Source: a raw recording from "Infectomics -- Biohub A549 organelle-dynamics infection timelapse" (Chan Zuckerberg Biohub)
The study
Live A549 human lung adenocarcinoma cells carrying a fluorescent organelle reporter and a viral-infection sensor were imaged in 3D over time on Mantis, a label-free and light-sheet microscope, with and without virus. With this marker, six uninfected fields (well C1) and six Zika fields (MOI 5, well C2) were filmed.

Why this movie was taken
It is one uninfected control field (no virus or vehicle), and was not chosen for what it shows. Top panel, fluorescence: green is G3BP1, a cytosolic protein that gathers in stress granules; magenta is the mCherry infection sensor. From general knowledge, not the record, such sensors are anchored in the endoplasmic reticulum and move into the nucleus once cut by the viral protease. Bottom panel: label-free phase of the same field, one plane. There are 66 frames, 30 min apart, from 3.5 to 36 h after the other wells were infected; frames 46 and 60 are empty (black). Scale 0.186 µm per pixel. Fluorescence is a projection that may not span the whole cell depth, at gamma 0.7 and fixed contrast; bright parts can saturate. Bleaching, drift and focus are uncorrected. Fields of one well may overlap.

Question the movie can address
Without virus, how do the cells, G3BP1 and the sensor look and behave over this period?

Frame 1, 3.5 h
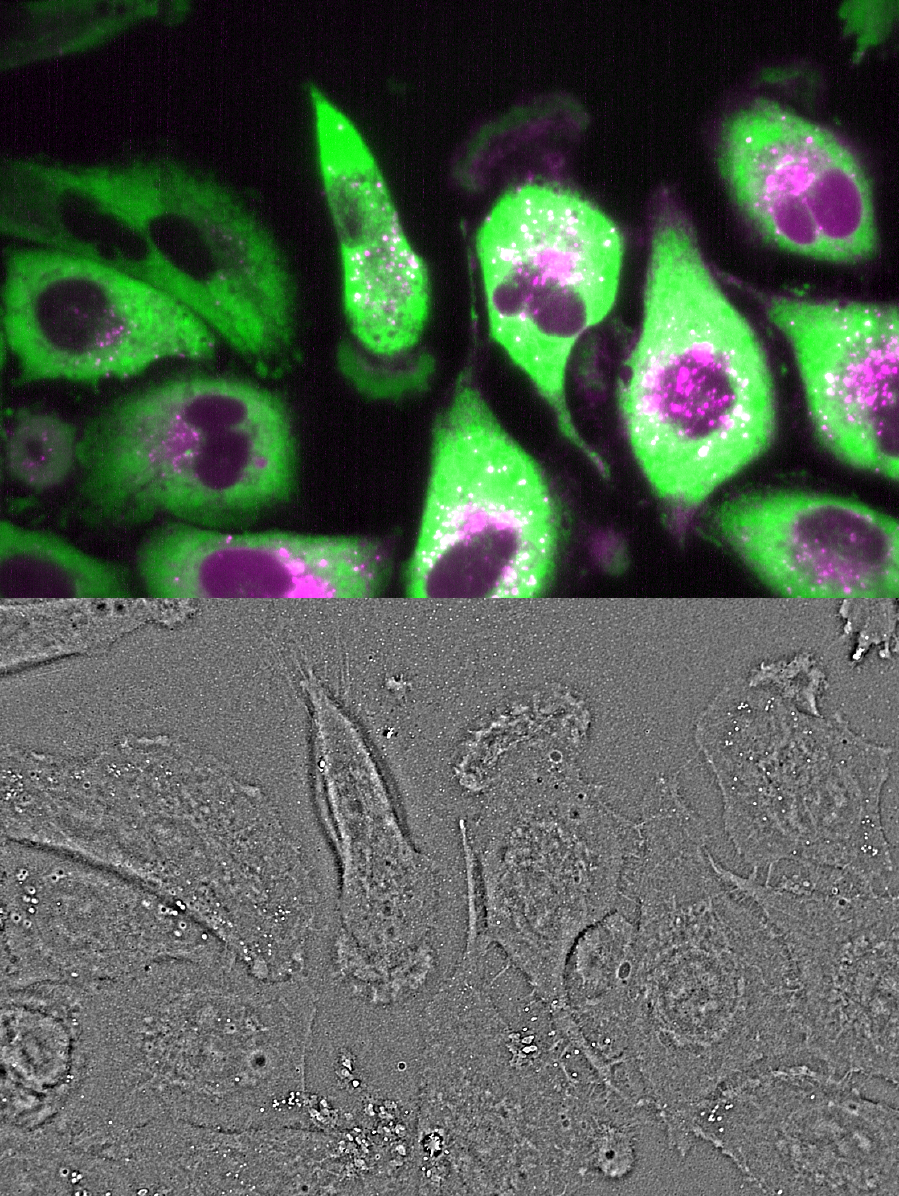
These are A549 lung adenocarcinoma cells growing without virus, spread on the substrate and polarised for crawling. The spindle-shaped cell has a ruffling lamella at one end and fine, probable retraction fibres at the other, and its neighbour extends a broad, thin ruffle.

G3BP1 is an RNA-binding protein that stays dispersed in the cytosol while translation runs normally. When stress stalls initiation, released mRNA lets it condense into stress granules. Here it fills the cytoplasm and spares the nuclei, at levels that differ greatly between cells, with no clear stress granules. The pale puncta coincide with sensor signal over bright, partly saturated G3BP1, so they cannot be read as G3BP1 condensates.

The mCherry sensor should stay tethered to the ER until a viral protease frees it to enter the nucleus. Instead of a clear ER network, it shows juxtanuclear clusters and scattered puncta, perhaps lysosomes, where mCherry resists degradation. Most nuclei hold a faint, even signal; without virus, this is baseline (leak, or out-of-focus light), not cleavage. In one cell, puncta overlie the nucleus, probably in cytoplasm above or below it.

Several cells have lobed or paired nuclei, plausible for this aneuploid line. The movie will test how stable this baseline is as cells move, divide or crowd.

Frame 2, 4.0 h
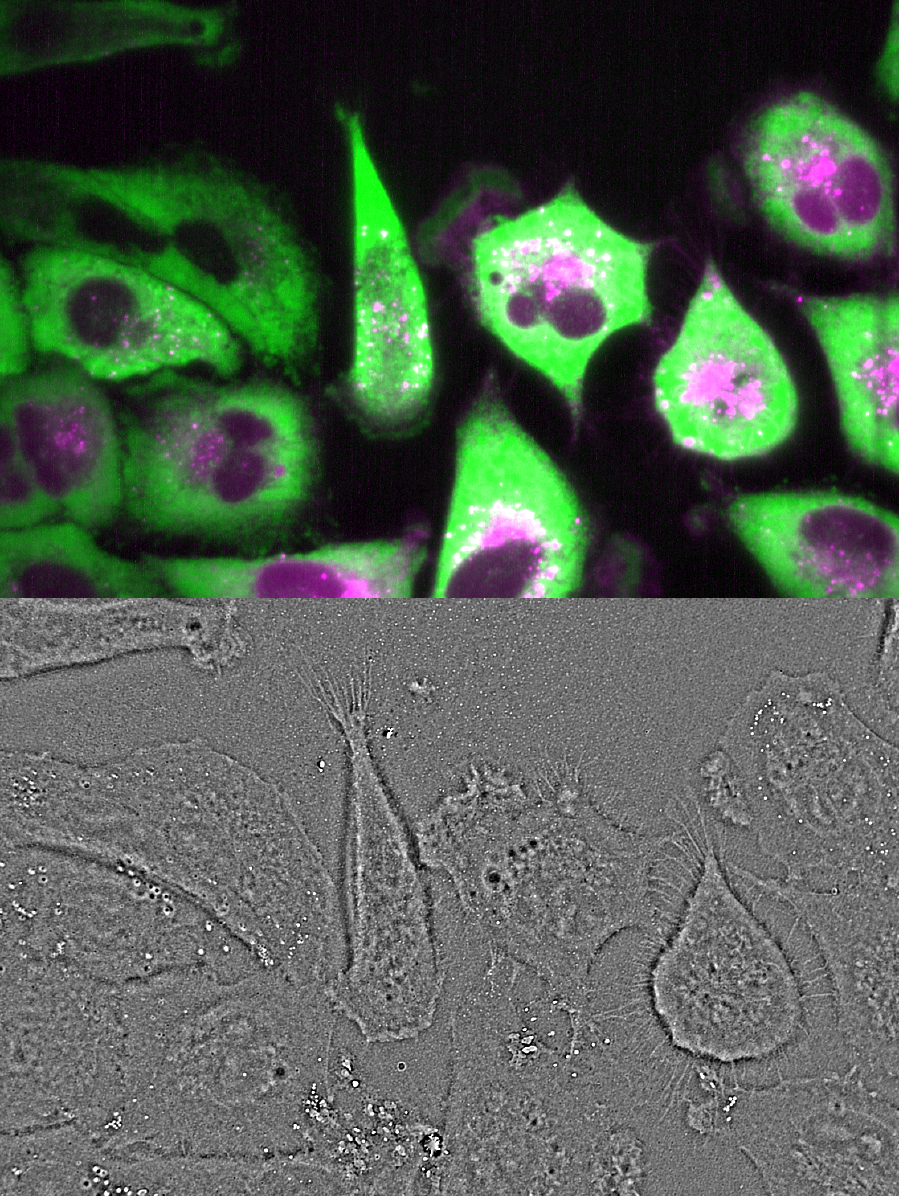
The cell whose puncta lay over its nucleus has retracted and partly rounded within 30 min, probably entering mitosis. It has become a compact teardrop, anchored by retraction fibres that mark its former footprint. Its clear G3BP1-free nucleus has disappeared: G3BP1 signal and a dense mCherry cluster now occupy the centre, with small dark patches. Nuclear envelope breakdown would let cytosolic G3BP1 in, and the patches could be chromosomes. Cytoplasm over the nucleus in a thicker cell could look similar, so division is not yet shown.

The neighbouring cell with paired nuclei has shortened its tail and shifted its ruffle sideways. A round vacuole excluding G3BP1 has appeared, possibly a macropinosome. The spindle cell keeps crawling, with its narrow rear trailing splayed fibres. At the left edge, a rounded cell has given way to a spread one, perhaps the same cell re-flattening.

G3BP1 remains dispersed, without clear stress granules, and intact nuclei show no obvious sensor gain.

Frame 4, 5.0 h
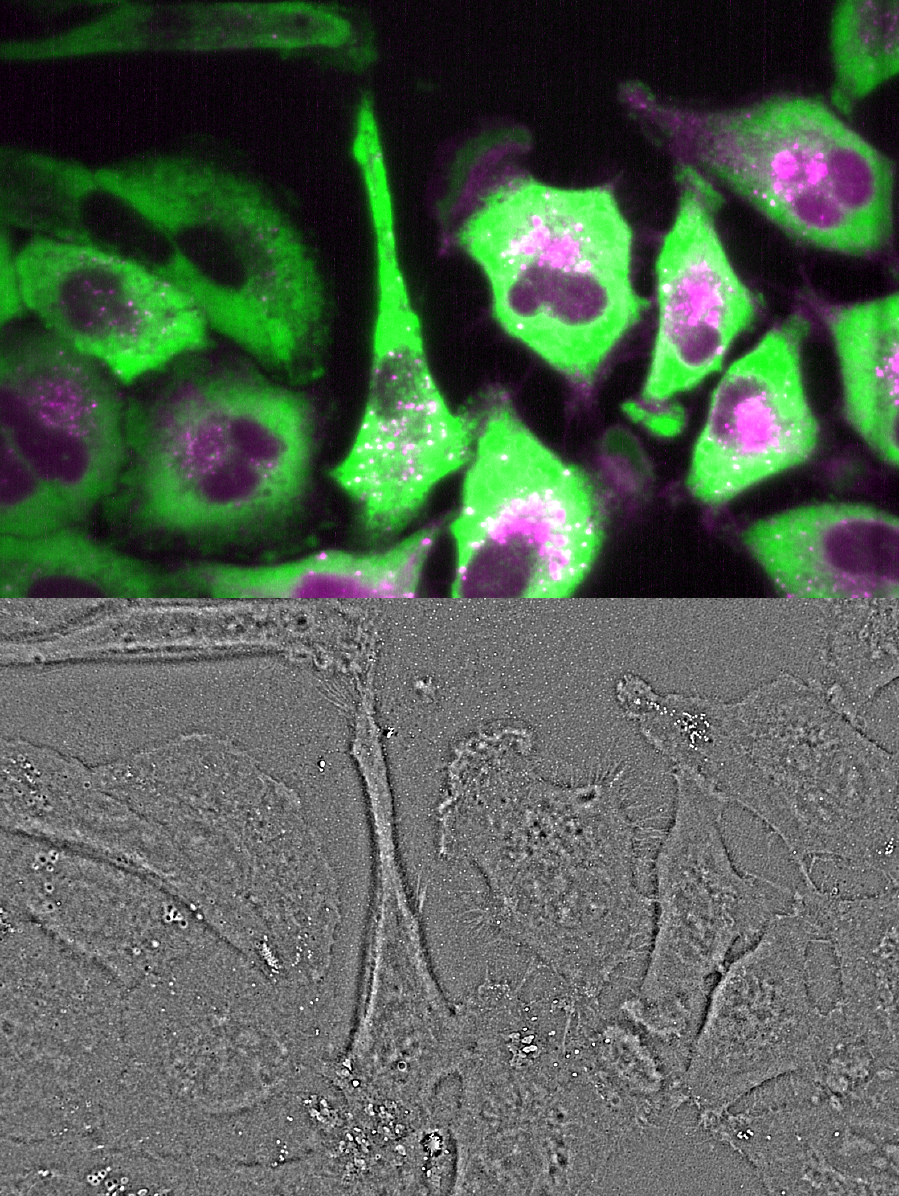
The teardrop cell has divided, confirming the mitosis suspected earlier. By 4.5 h it had become two vigorously blebbing halves joined by a narrow neck, as in late cytokinesis, when actomyosin contraction raises pressure and membrane bulges where the cortex is weak. Apoptosis can also bleb, but within another 30 min both halves had spread into smooth-edged cells with rebuilt nuclei. Whether the final bridge has been cut is not resolved.

Each daughter inherited a dense mCherry cluster, mostly on the side of its nucleus away from its sister, possibly because these organelles gathered around the spindle poles. The new nuclei again exclude G3BP1 and show no clear sensor gain, so opening the envelope did not leave a false infection signal. No clear stress granules accompany division.

The spindle cell has stretched into a long, thin tail while its front widened. The neighbour with paired nuclei has relocated its ruffle twice and lost its vacuole; its nuclei now look joined, so they may be lobes of one.

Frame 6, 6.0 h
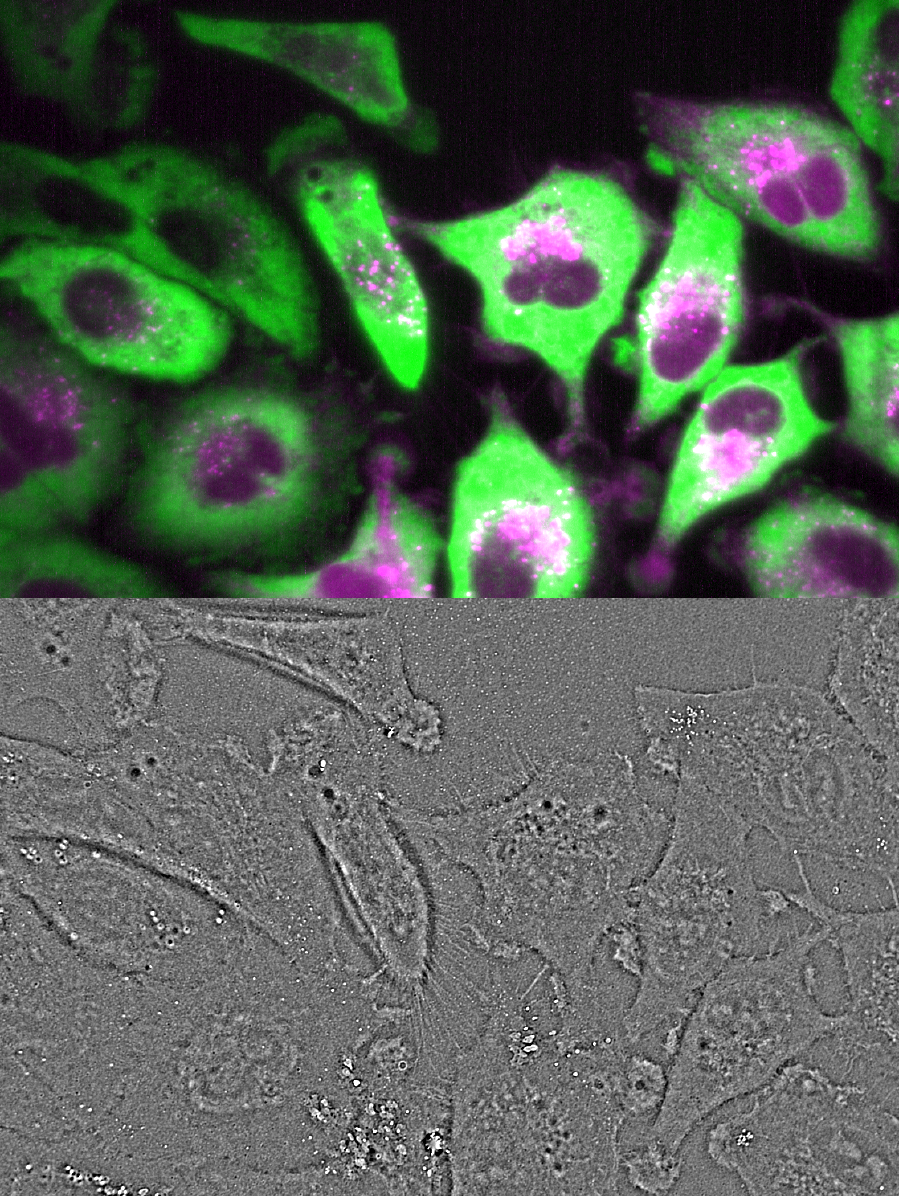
The spindle cell has reversed its polarity. At 5.0 h it trailed a long tail behind a broad front. By 5.5 h the tail had narrowed and a new ruffle had formed on the flank of the body. By 6.0 h a ruffle caps the former tail end, and the former front has become a smooth, pointed rear with splayed retraction fibres. Probably Rac-driven actin assembly switched ends while contraction pulled in the old front. Two vacuoles excluding G3BP1 lie just behind the new ruffle, fitting macropinosomes.

The daughters keep spreading. The upper one's nucleus has clearly enlarged, as expected when chromatin decondenses and import resumes in early G1, and both mCherry clusters still face away from the sister.

The lobed-nucleus cell lost its broad ruffle through small marginal protrusions, then drew out tapered extensions.

G3BP1 stays dispersed through this remodelling, and nuclei show no clear sensor gain. mCherry also marks thin ruffles, where ER is usually sparse, so some sensor may be at the plasma membrane or untethered.

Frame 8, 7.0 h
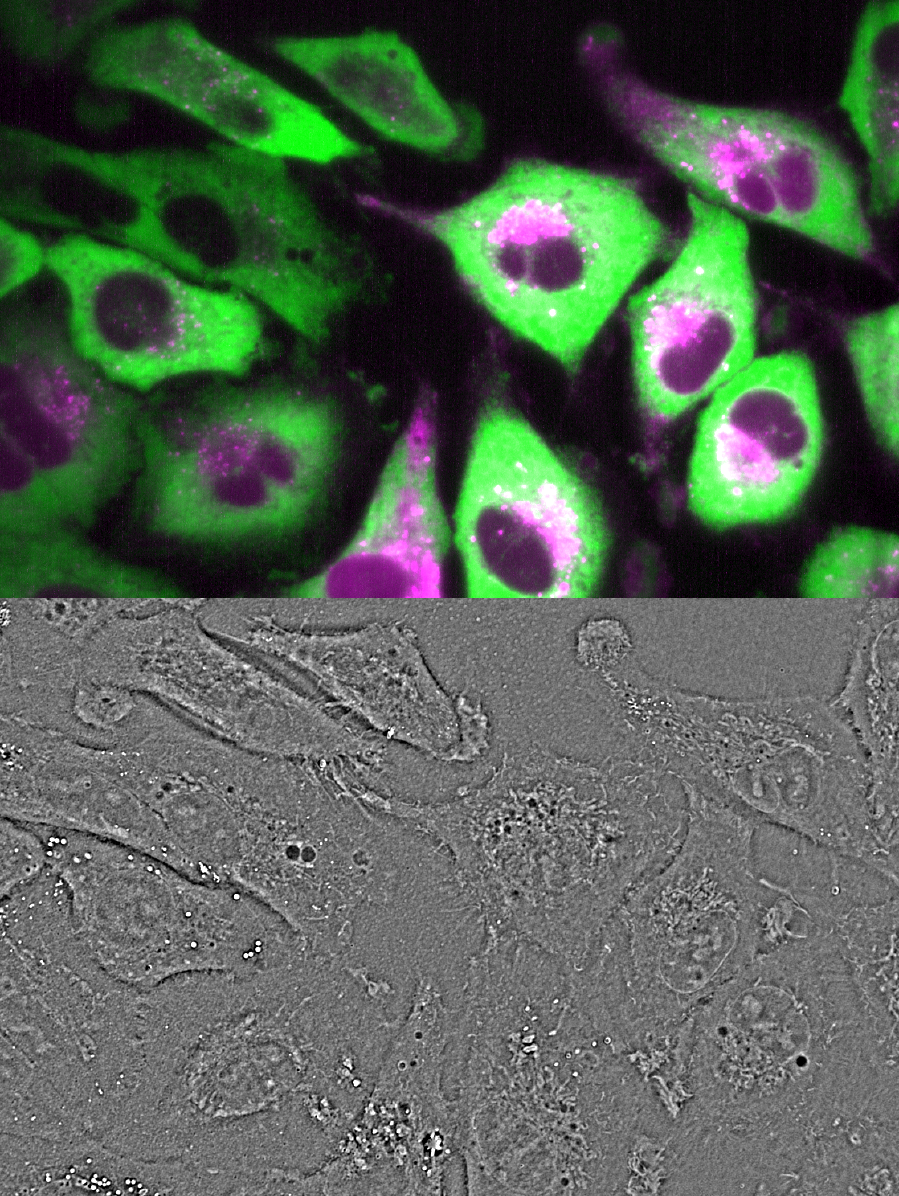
The spindle cell has acted on its reversed polarity: it has crawled roughly a body length toward its new ruffle, with its former front now following as the rear. The reversal was therefore a sustained change of direction. As it moved, the cell flattened and its nucleus became distinct. It now lies alongside a neighbour that is ruffling and advancing the opposite way.

The lobed-nucleus cell has withdrawn its lower tail but kept a thin process where it had reached the spindle cell, possibly drawn out by their contact. A pale strip again separates its nuclear lobes, so two abutting nuclei remain possible.

The lower daughter has pulled in its tapered ends and become compact beside its sister, while both nuclei remain clear.

G3BP1 stays dispersed. One cell at the lower edge, rich in mCherry throughout, has a nucleus conspicuously brighter than the others. It already looked this way at 6.0 h, so high reporter expression or leak is likelier than new cleavage, and nuclear brightness alone would be a poor infection criterion.

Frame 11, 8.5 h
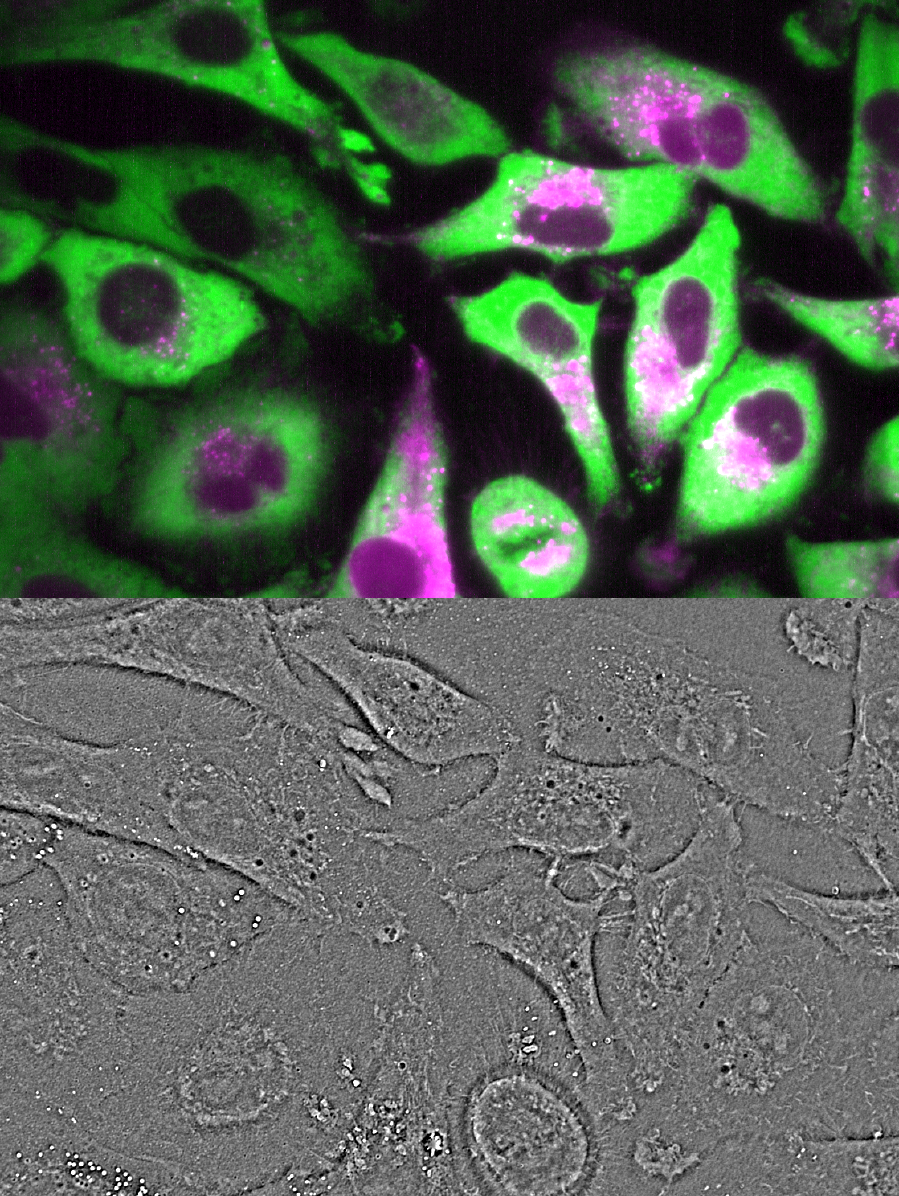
The lobed-nucleus cell has divided and a neighbour is following it, so this uninfected population is actively cycling. At 7.5 h the first cell had rounded up on radiating retraction fibres. Its chromosomes formed a single G3BP1-free bar, a metaphase-like plate, between two mCherry clusters. By 8.0 h it was two cells with small nuclei, and by 8.5 h both had spread. If it had two nuclei, one spindle pooled their chromosomes: only one bar formed, and each daughter appears to have one nucleus. A cell at the right edge also rounded at 7.5 h and was replaced by two bodies by 8.0 h, probably a further division mostly out of view.

The neighbour below has now reached the same stage, again with mCherry clusters on both sides of its plate. This supports the earlier guess that these organelles gather at the spindle poles, which would share them between daughters. The arrangement is temporary: in the upper daughter of the earlier division, the cluster has shifted to the side of the nucleus near its sister.

G3BP1 forms no clear stress granules, and the reformed nuclei show no obvious sensor gain.

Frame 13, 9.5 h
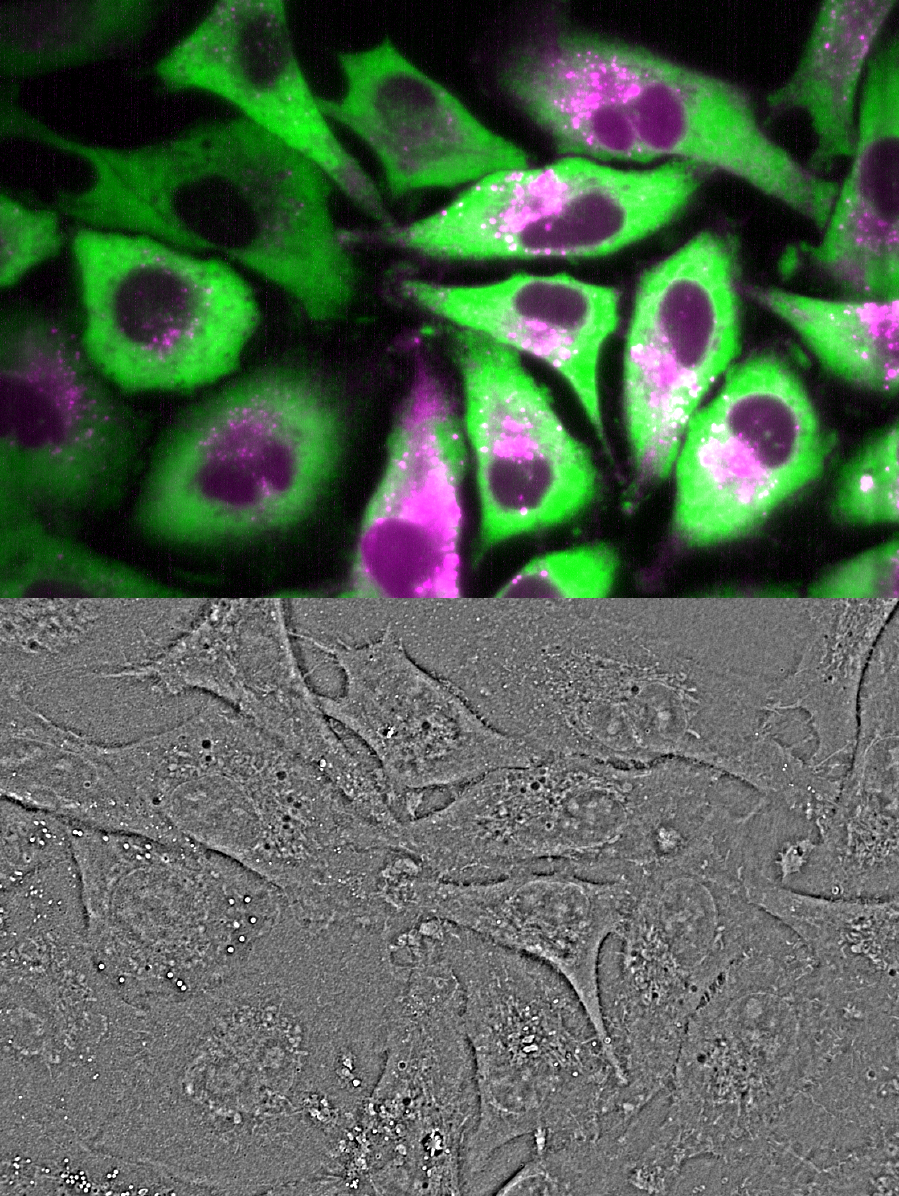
The neighbour below has finished mitosis, so its plate led to a normal-looking exit. By 9.0 h it had split into two, one partly out of view. The visible daughter had a ragged margin and a small, irregular nucleus; by 9.5 h it had spread, and its nucleus was larger, smoother and again free of G3BP1. This is consistent with chromatin decondensing and import resuming inside a rebuilt envelope.

Its mCherry organelles moved quickly: much of the signal lay on the sister-facing side at 9.0 h but formed a cluster on the opposite side by 9.5 h. Probably they follow the centrosome or turn with the nucleus, so cluster position after division is a poor record of the spindle axis.

The Y-shaped cell above has drawn its cluster from its lower process back beside its nucleus, while thinning that process and extending sideways. At upper left, a formerly ruffling end has become a slender tail, suggesting another polarity switch.

No clear stress granules or nuclear sensor gain accompany this.

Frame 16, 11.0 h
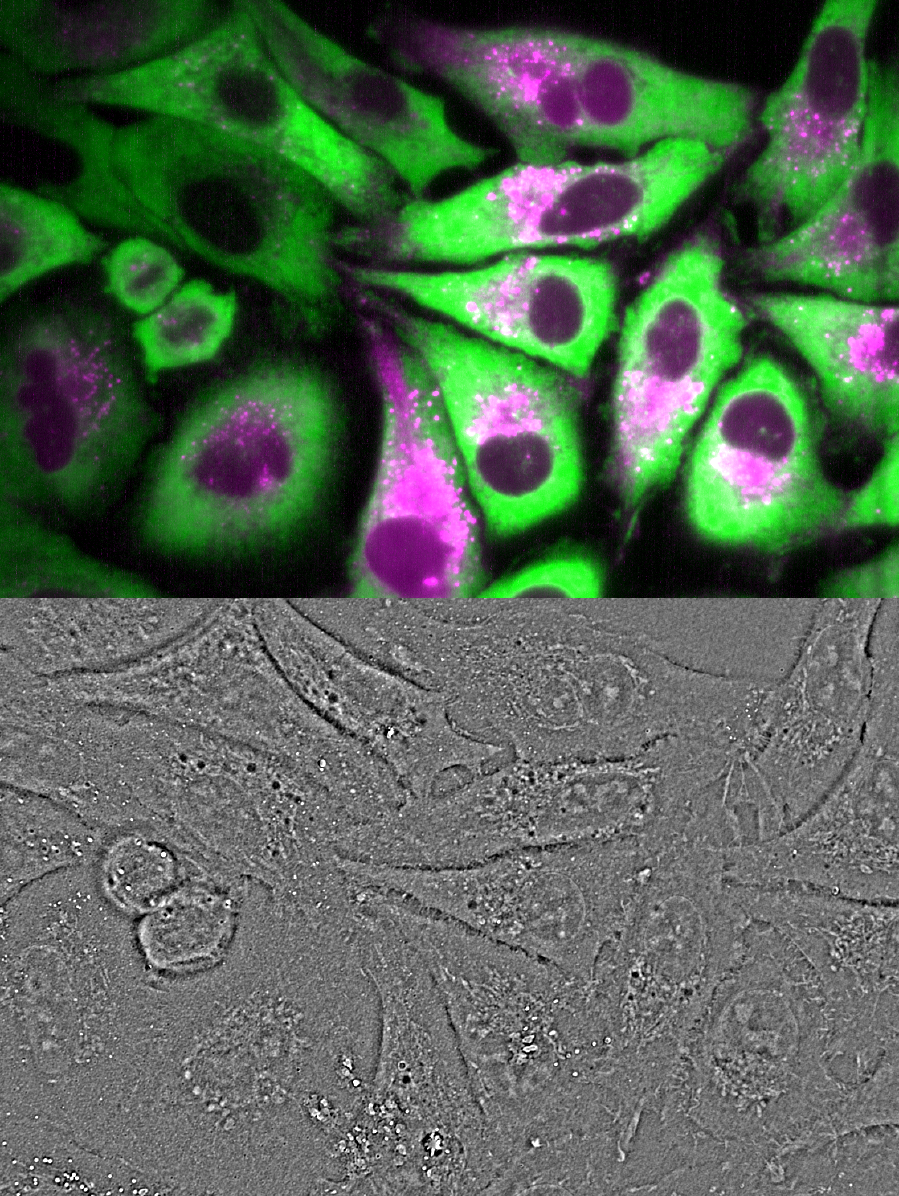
A fourth clearly seen cell has divided, and it went through mitosis quickly. It was still flat at 10.0 h, with a G3BP1-free nucleus. By 10.5 h it was a sphere with G3BP1 throughout its interior, as expected once the nuclear envelope opens. By 11.0 h it was two rounded cells pressed together, each with a dark central patch, probably chromosomes or a nucleus re-forming. Envelope breakdown to two cells thus took under an hour. The sphere's lower brightness may partly reflect a tall cell outgrowing the projection depth.

The Y-shaped cell has withdrawn its lower process and become a wedge. Its nuclear long axis turned about a quarter-turn while its mCherry cluster swung the same way, from below the nucleus to the side facing the remaining process. This favours the earlier idea that cluster and nucleus turn together, perhaps through the centrosome, though reshaping could mimic rotation.

G3BP1 again forms no clear stress granules, and intact nuclei show no obvious sensor gain.

